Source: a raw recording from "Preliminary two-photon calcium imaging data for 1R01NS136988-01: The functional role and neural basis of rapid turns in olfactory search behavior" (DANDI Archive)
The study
In the fruit fly's central complex, GLNO neurons carry self-motion information through the paired noduli to the compass (EPG) neurons, which track heading. The authors image left and right GLNO neurons in tethered flying Drosophila during mechanical or visual stimulation simulating rotation at different speeds, to ask how mechanosensation contributes to estimating self-rotation during rapid flight turns (saccades).

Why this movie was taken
It is one of many sessions, here with mechanosensory stimulation of a 3-day-old female (sub-13; R76E11-Gal4 driving UAS-GCaMP7f and UAS-tdTomato). The two noduli lie one above the other; which is the fly's left is not stated. Left panel: GCaMP7f, brighter with calcium. Right panel: tdTomato, activity-independent reference, same field. The file's channel labels appear swapped, so this assignment is inferred. The excerpt lasts 59.67 s (157 frames, about 0.38 s apart), each the average of 6 raw frames, background-subtracted, smoothed and enlarged 4x, with a separate fixed contrast per panel. Motion and bleaching were not corrected. Scale, stimulus times and wing movements are not given; the picture may be rotated or mirrored. The clip was not chosen for its content and may be uneventful.

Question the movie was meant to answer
Does GCaMP signal in either nodulus change over the session, relative to tdTomato, and do the two sides behave alike or differently?

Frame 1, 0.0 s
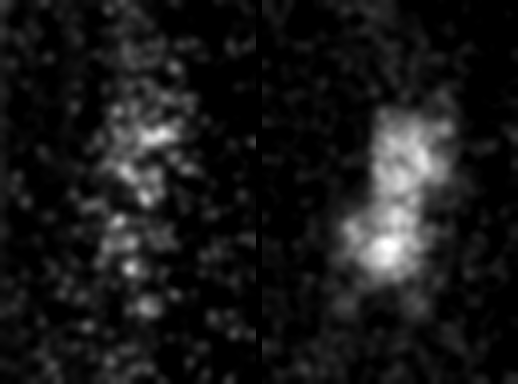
The two noduli, small paired neuropils of the fly's central complex, are where GLNO neurons deliver self-motion signals. Each GLNO neuron collects input in the gall and lateral accessory lobe and sends boutons to the dorsal nodulus of the same side (PMC6283239), so the two noduli should report left and right GLNO activity separately. In connectomic work they contact PEN neurons there, and nodulus input neurons of this class are thought to be mostly inhibitory (PMC9477501). PEN neurons carry rotation signals to the EPG compass, and in walking flies their activity flip-flops between the noduli as the fly turns (PMC5440168). Opposite changes in GLNO would be a plausible code for turn direction, and shared changes would suggest something less directional, such as arousal or flight state.

The tdTomato reference shows the arbors filling two adjoining compartments, the lower with an especially dense core. GCaMP7f is about one and a half times stronger across the upper nodulus than the lower, although their tdTomato is nearly equal, so the upper terminals probably hold more calcium at this moment. One frame cannot tell whether that is a resting difference or a passing bout. Single bright grains are probably photon noise rather than active boutons.

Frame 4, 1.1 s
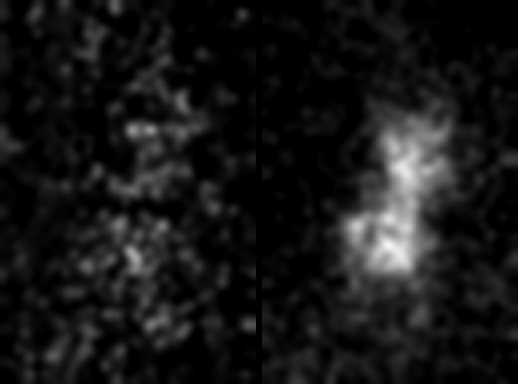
The GLNO terminals in the upper nodulus fall quiet within the first half second, and both noduli then stay at low calcium. The upper GCaMP7f drops to near the lower side's level by 0.4 s and remains there to 1.1 s, while its tdTomato changes much less. A fall this quick suits GCaMP7f after firing stops, since its half-decay in fly neurons is roughly 0.3 s (PMC10060165). The raised upper signal at the start was therefore probably the tail of a bout that began before the clip, rather than a resting difference between sides.

The lower nodulus shows only a slight lift at 0.8 s, too small to call a response. The bright grains that move from frame to frame are noise, whereas a real calcium rise should lift much of a compartment together. The tdTomato-filled arbors keep their two-compartment form. Either no effective stimulus has arrived since the upper bout ended, or any response is too small to detect here, so 0.4 to 1.1 s serves as a provisional baseline for both sides.

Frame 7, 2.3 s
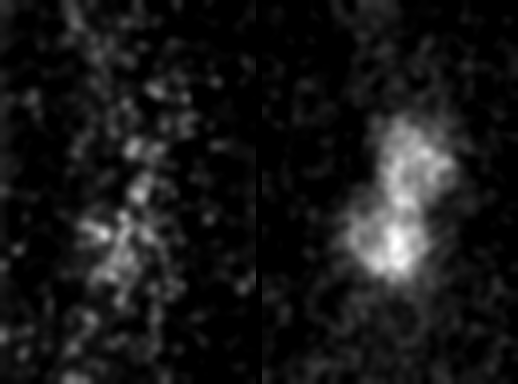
The GLNO terminals in the lower nodulus switch on here, while those in the upper nodulus do not. At 1.5 and 1.9 s GCaMP7f brightens across much of the lower compartment rather than in isolated grains, to about twice its level in the first second. By 2.3 s it has only partly fallen. An onset within one frame and a signal held for most of a second suggest a burst of firing, or several, that may not be over. The upper nodulus stays at or slightly below its earlier level throughout.

tdTomato in the lower nodulus brightens by only a few per cent over the same frames and is still bright at 2.3 s when GCaMP has dipped, so movement or focus cannot explain the rise.

This one-sided activity could unbalance input to the left and right PEN neurons, as a turn signal should. If GLNO is inhibitory, as suspected, the PEN neurons in the active nodulus would be the ones held back. The trigger, whether stimulus, the fly's own steering or spontaneous firing, is unknown.

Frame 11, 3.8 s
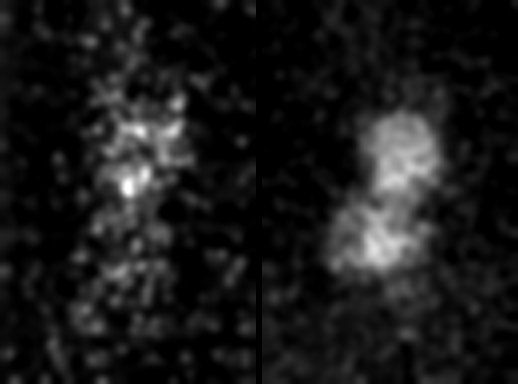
The GLNO neurons now shift activity from one nodulus to the other, the clearest sign so far that the two sides can behave oppositely. The lower terminals fire again: GCaMP7f spreads across that compartment at 2.7 s and peaks at 3.1 s while the upper stays near baseline. By 3.4 s the lower signal has dropped and the upper has risen, and at 3.8 s the upper leads as the lower fades. This second, stronger lower rise makes the earlier one more believable.

tdTomato varies too, with a sharp lower core at 3.1 s and a fuller upper compartment at 3.8 s, so focus shifts may exaggerate the effect. They hardly explain it all, since both noduli stay well labelled and the lower core is still bright at 3.4 s when its GCaMP has dropped.

Such a switch would suit a reversal in sensed or intended rotation, tipping the PEN balance the other way. Shared arousal would not predict it. Whether a stimulus or the fly's own steering drove it is unknown.

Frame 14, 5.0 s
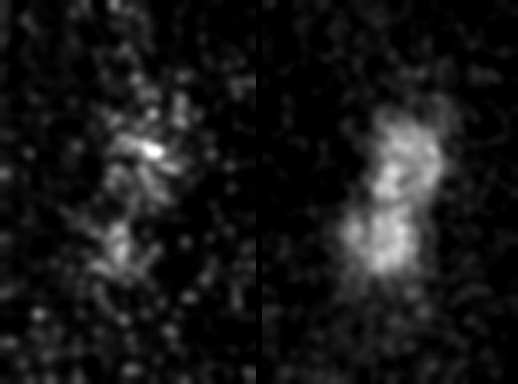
The GLNO terminals in the upper nodulus build to the strongest calcium rise so far, then begin to shut down. GCaMP7f fills most of that compartment at 4.2 and 4.6 s, at roughly three times its quiet level. By 5.0 s it has dropped by more than a third, leaving one intense patch and fainter strands, yet it is still about twice the quiet level. Counting from its start near 3.4 s, calcium stayed high for over a second, which suggests sustained or repeated firing rather than one brief burst. The fall within a single frame suits GCaMP7f decay once firing has stopped.

The lower nodulus is at baseline at 4.2 and 4.6 s and only slightly up by 5.0 s, too little to call a second switch. The upper tdTomato is about a tenth brighter than usual at the peak and the lower about a tenth dimmer, so a focus shift may exaggerate the asymmetry, but it is far too small to produce a threefold change.

This strengthens the reading of opposed activity, as a directional rotation signal would produce. Whether a stimulus or the fly's own steering caused it remains open.

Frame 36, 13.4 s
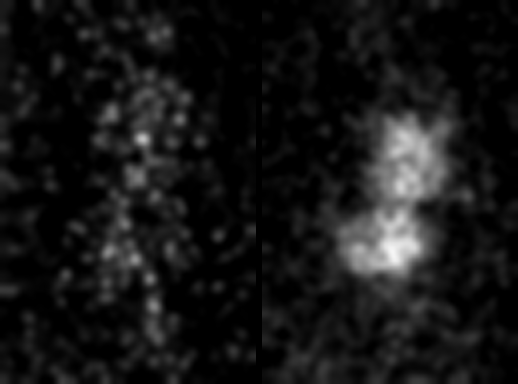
The GLNO terminals pass activity to the lower nodulus, rest, and then go through a larger bout that both sides join before returning to baseline. About a second after the upper rise ends, the lower compartment lights up at 6.1 to 6.5 s, to roughly twice its quiet level, while the upper stays low. Both noduli are quiet from 7.7 to 8.8 s. At 9.2 s GCaMP7f jumps in both within one frame, more strongly in the upper. The upper side weakens from 9.6 s and is near baseline by 10.3 s, while the lower takes over and stays high to 11.5 s. Because GCaMP7f falls by half in roughly 0.3 s in fly neurons (PMC10060165), more than two seconds of raised signal implies continued or repeated firing. By 12.2 s the lower terminals are quiet, and both sides remain low at 13.4 s.

tdTomato dips briefly around 8.8 s but otherwise keeps both compartments well filled, so lost focus or bleaching cannot explain these changes.

The joint rise at 9.2 s shows that the two sides are not strictly opposed. A shared drive, perhaps flight state or stimulus onset, may add to a directional signal that then favours one side. Its trigger remains unknown.

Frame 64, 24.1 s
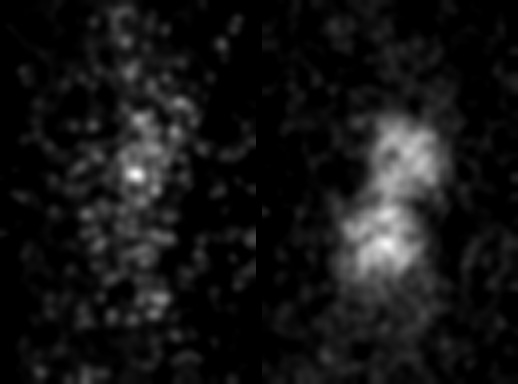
The GLNO terminals fire in two strong lower-nodulus bouts here, and weaker upper-nodulus bouts fall before, between and after them. A modest upper rise at 13.8 to 14.2 s gives way to a lower bout from 14.5 to 16.1 s, at about three times the quiet level while the upper stays low. The upper side then rises twice, at 17.2 and 18.7 s. Both are quiet at 19.1 s, and GCaMP7f floods the lower compartment from 19.5 s to a peak at 20.3 s, the strongest so far. It is nearly gone by 21.0 s, as expected from GCaMP7f decay once firing stops. After two quiet seconds the upper nodulus lights up within one frame at 23.3 s and is fading but still raised at 24.1 s.

The lower tdTomato brightens by about a tenth during the lower bouts, far less than GCaMP, so movement cannot explain them.

Lower bouts have now come roughly every 4 to 5 s, which hints at a repeated stimulus or rhythmic steering. The silent gap before 23.3 s argues against a simple seesaw in which one side fires as soon as the other stops. Separate rotation-related inputs to each side fit better. Any suppression of the quiet side could be hidden, since its baseline is near the detection floor.

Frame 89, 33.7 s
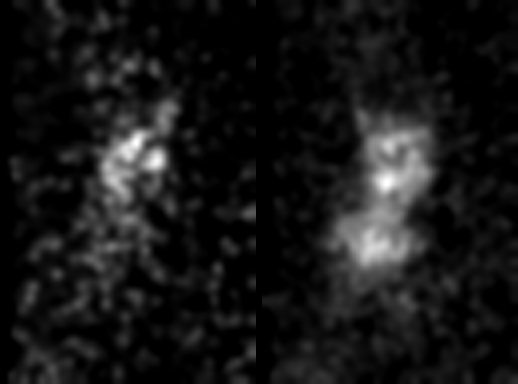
The GLNO terminals exchange activity repeatedly here, one lower bout followed by a run of upper bouts. The lower nodulus fires from 25.2 to 26.0 s, at nearly three times its quiet level while the upper stays flat. Less than a second later the upper side rises at 26.8 s, then again at 27.5 to 28.7 s with a clear peak at 28.3 s. A shorter upper rise comes at 31.0 to 31.4 s. From 32.9 to 33.7 s GCaMP7f spreads across the upper compartment and stays high, so firing probably continued beyond one burst. The lower nodulus stays near baseline from 26.8 s onward.

No lower bout appears near 30 s, where the earlier spacing would predict one. tdTomato in both noduli dims by about a tenth to a sixth around 30 s, which might hide a weak response but not a strong one. The upper tdTomato is little changed at the 28.3 and 32.9 s rises, so these are probably calcium.

The upper side can therefore fire several times without the lower joining in, and its 31.0 s rise follows no lower bout, so it cannot be a rebound from one. This favours separate drive to each side. The trigger remains unknown.

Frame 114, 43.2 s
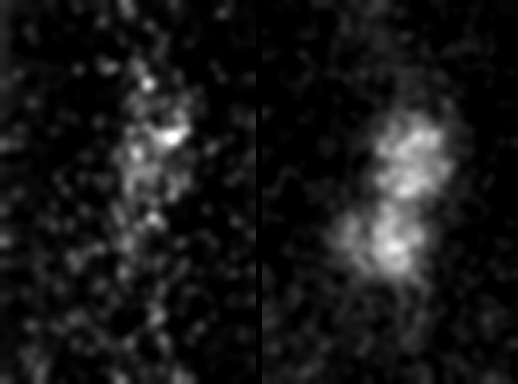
The GLNO terminals alternate lower, upper, lower, upper in this stretch, with some very fast handovers. The lower nodulus takes over from the upper at 34.0 s, peaks at 34.4 s at about three times its quiet level and holds to 35.6 s. The upper then fires at 36.0 to 37.1 s, as strongly as in any bout so far, and again around 38.6 s after only a partial dip. By 40.5 s the upper side is quiet, and the lower brightens clearly at 40.9 to 41.3 s. Within the next frame, at 41.7 s, the lower has returned to near baseline and the upper has doubled. The upper dips at 42.1 s and rises again to 42.8 s, partly concentrated in one patch, perhaps because only some branches are active.

tdTomato in the lower nodulus stays bright at 41.7 s after its GCaMP has fallen, so bleaching or lost focus cannot explain that decline.

Handovers within one frame, in both directions, make some reciprocal coupling plausible, although separate inputs to each side, such as successive opposite turns, would look the same. In walking flies the PEN populations of the two noduli also flip-flop as the fly turns one way and then the other (PMC5440168). Without stimulus or wing records, the alternation cannot be tied to a cause.

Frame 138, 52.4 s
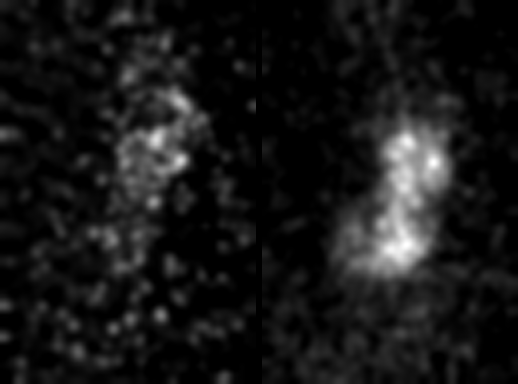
The GLNO terminals carry out two rounds of reversal, lower to upper and again lower to upper, within about eight seconds. As the upper side fades, the lower nodulus fires from 44.0 to 45.1 s at more than twice its quiet level. By 45.5 s the upper has begun to take over, and it stays active to 48.6 s with two peaks, at 45.9 and 47.4 s. More than three seconds of raised calcium means sustained or repeated firing. At 49.3 s the lower terminals take over again and remain high to 50.9 s, while the upper is nearly silent until it starts to recover at 50.9 s. At 51.3 s the upper leads over a weak lower signal, which could be calcium still clearing. The upper peaks at 52.0 s and has dropped by nearly half at 52.4 s.

tdTomato fills both compartments throughout. The upper reference dims by about a fifth at 50.5 s, but the upper GCaMP was already at its lowest at 50.1 s when that reference was normal.

Such quick exchanges in both directions favour opposed drive, as expected if successive turns reverse the bias on PEN neurons. Mutual inhibition remains possible, and quiet gaps and repeated upper bouts seen earlier show that strict alternation is not obligatory.

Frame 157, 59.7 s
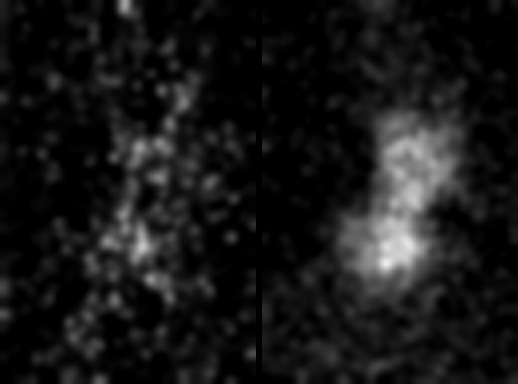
The GLNO terminals alternate to the end, lower, then upper, then weakly lower. The lower nodulus fires moderately from 53.6 to 54.3 s, at about twice its quiet level. Both are near baseline at 55.8 s. GCaMP7f then rises in the upper compartment from 56.6 s and peaks at 57.4 s, the upper side's strongest response in the clip, before waning from 57.8 s while the lower stays low. The climb of about a second suggests repeated firing. By 58.5 s the two sides are similar, and at 58.9 to 59.3 s the lower modestly leads before fading.

The upper tdTomato is close to its usual level at the 57.4 s peak, so that rise is calcium. The lower reference brightens at 58.9 s, so focus may inflate the weaker handover. Both compartments remain labelled at 59.7 s, so the final quiet is not lost tissue.

Across the clip, GLNO activity is mostly one-sided and alternating, and both sides share a rhythm of about 4.8 s in near opposite phase. That could supply PEN neurons with a turn-direction signal. The regularity would suit a repeated stimulus, but rhythmic steering would look the same, and the movie cannot tell them apart.

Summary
GLNO neurons bring self-motion signals to the noduli, where in connectomic work they contact PEN neurons and are probably inhibitory (PMC9477501). PEN imbalance moves the EPG heading bump, and in walking flies PEN activity flip-flops between the noduli with turn direction (PMC5440168). Here the upper terminals start raised and fall quiet within half a second. From then on the two noduli produce repeated calcium rises to two or three times their quiet level, nearly always on one side at a time. The main lower bouts are at 1.5 to 3.1, 6.1, 9.2 to 11.5, 14.5 to 16.1, 19.5 to 20.7, 25.2 to 26.0, 34.0 to 35.6, 41, 44 to 45, 49.3 to 50.9 and 54 s, with a weak one at 59 s. The main upper bouts are at 3.4 to 5.0, 9.2, 17.2, 18.7, 23.3, 26.8, 28.3, 31.0, 32.9 to 33.7, 36.0 to 37.1, 38.6, 41.7, 42.8, 45.5 to 48.6, 51.3 to 52.4 and 56.6 to 58.1 s, with a weak one at 14 s. The strongest are the lower at 20.3 s and the upper at 57.4 s.

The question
Partly answered. GCaMP changes in both noduli relative to tdTomato. During strong bouts it rises nearly threefold over quiet frames while tdTomato in the same nodulus rises only about 9 to 15 per cent, so calcium is the main cause, with focus, movement or slight channel mixing adding a little. The sides usually behave differently. Their GCaMP is negatively correlated (about -0.4, also as a ratio to tdTomato). One side alone is clearly raised in 95 of 157 frames, and both together in two, at 9.2 to 9.6 s. They are not mirror images, since both are quiet for about a fifth of the clip and the upper can fire repeatedly without the lower, as at 26.8 to 33.7 s. Neither reference fades by more than a few per cent. Without stimulus times, wing records or left-right identity, the movie cannot show that mechanosensation drives the changes or which turn direction each side signals.

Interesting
1. Both noduli follow a rhythm of about 4.8 s in near opposite phase, present in both halves of the clip. The upper side rises in all twelve cycles and the lower in all but the one near 30 s. Three other mechanosensory and two visual sessions show no clear 4.8 s rhythm, so it is not a general property of GLNO. A faint ripple at the same period, about one part in a hundred of the largest responses, also runs through the tdTomato channel's background away from the arbors, which might be stray stimulus light or movement. Confident of the rhythm, unsure of its source: align both ratio traces to stimulus and wing records, and compare unstimulated trials.

2. Handovers run both ways. Once an upper bout ends, lower activity can follow within one frame to about 1.5 s. Lower bouts are often followed by an upper one within about a second, but sometimes only after 2 to 3 s. Neither side consistently leads. Mutual inhibition or rebound could contribute, but the upper rise at 31.0 s with no preceding lower bout suggests separate input to that side. Moderately sure: reverse the stimulus sequence, and silence GLNO on one side.

3. The balance shifts from lower to upper. The lower side is clearly active in about 40 per cent of frames in the first 20 s, then 19 and 31 per cent in the next two thirds, while the upper grows from 21 to 37 and 42 per cent. tdTomato changes by no more than about 5 per cent, so bleaching or drift is unlikely. This may be side-specific adaptation, a changing stimulus or a drift in the fly's turning bias. Low confidence in the cause: repeat identical stimuli and vary the interval.

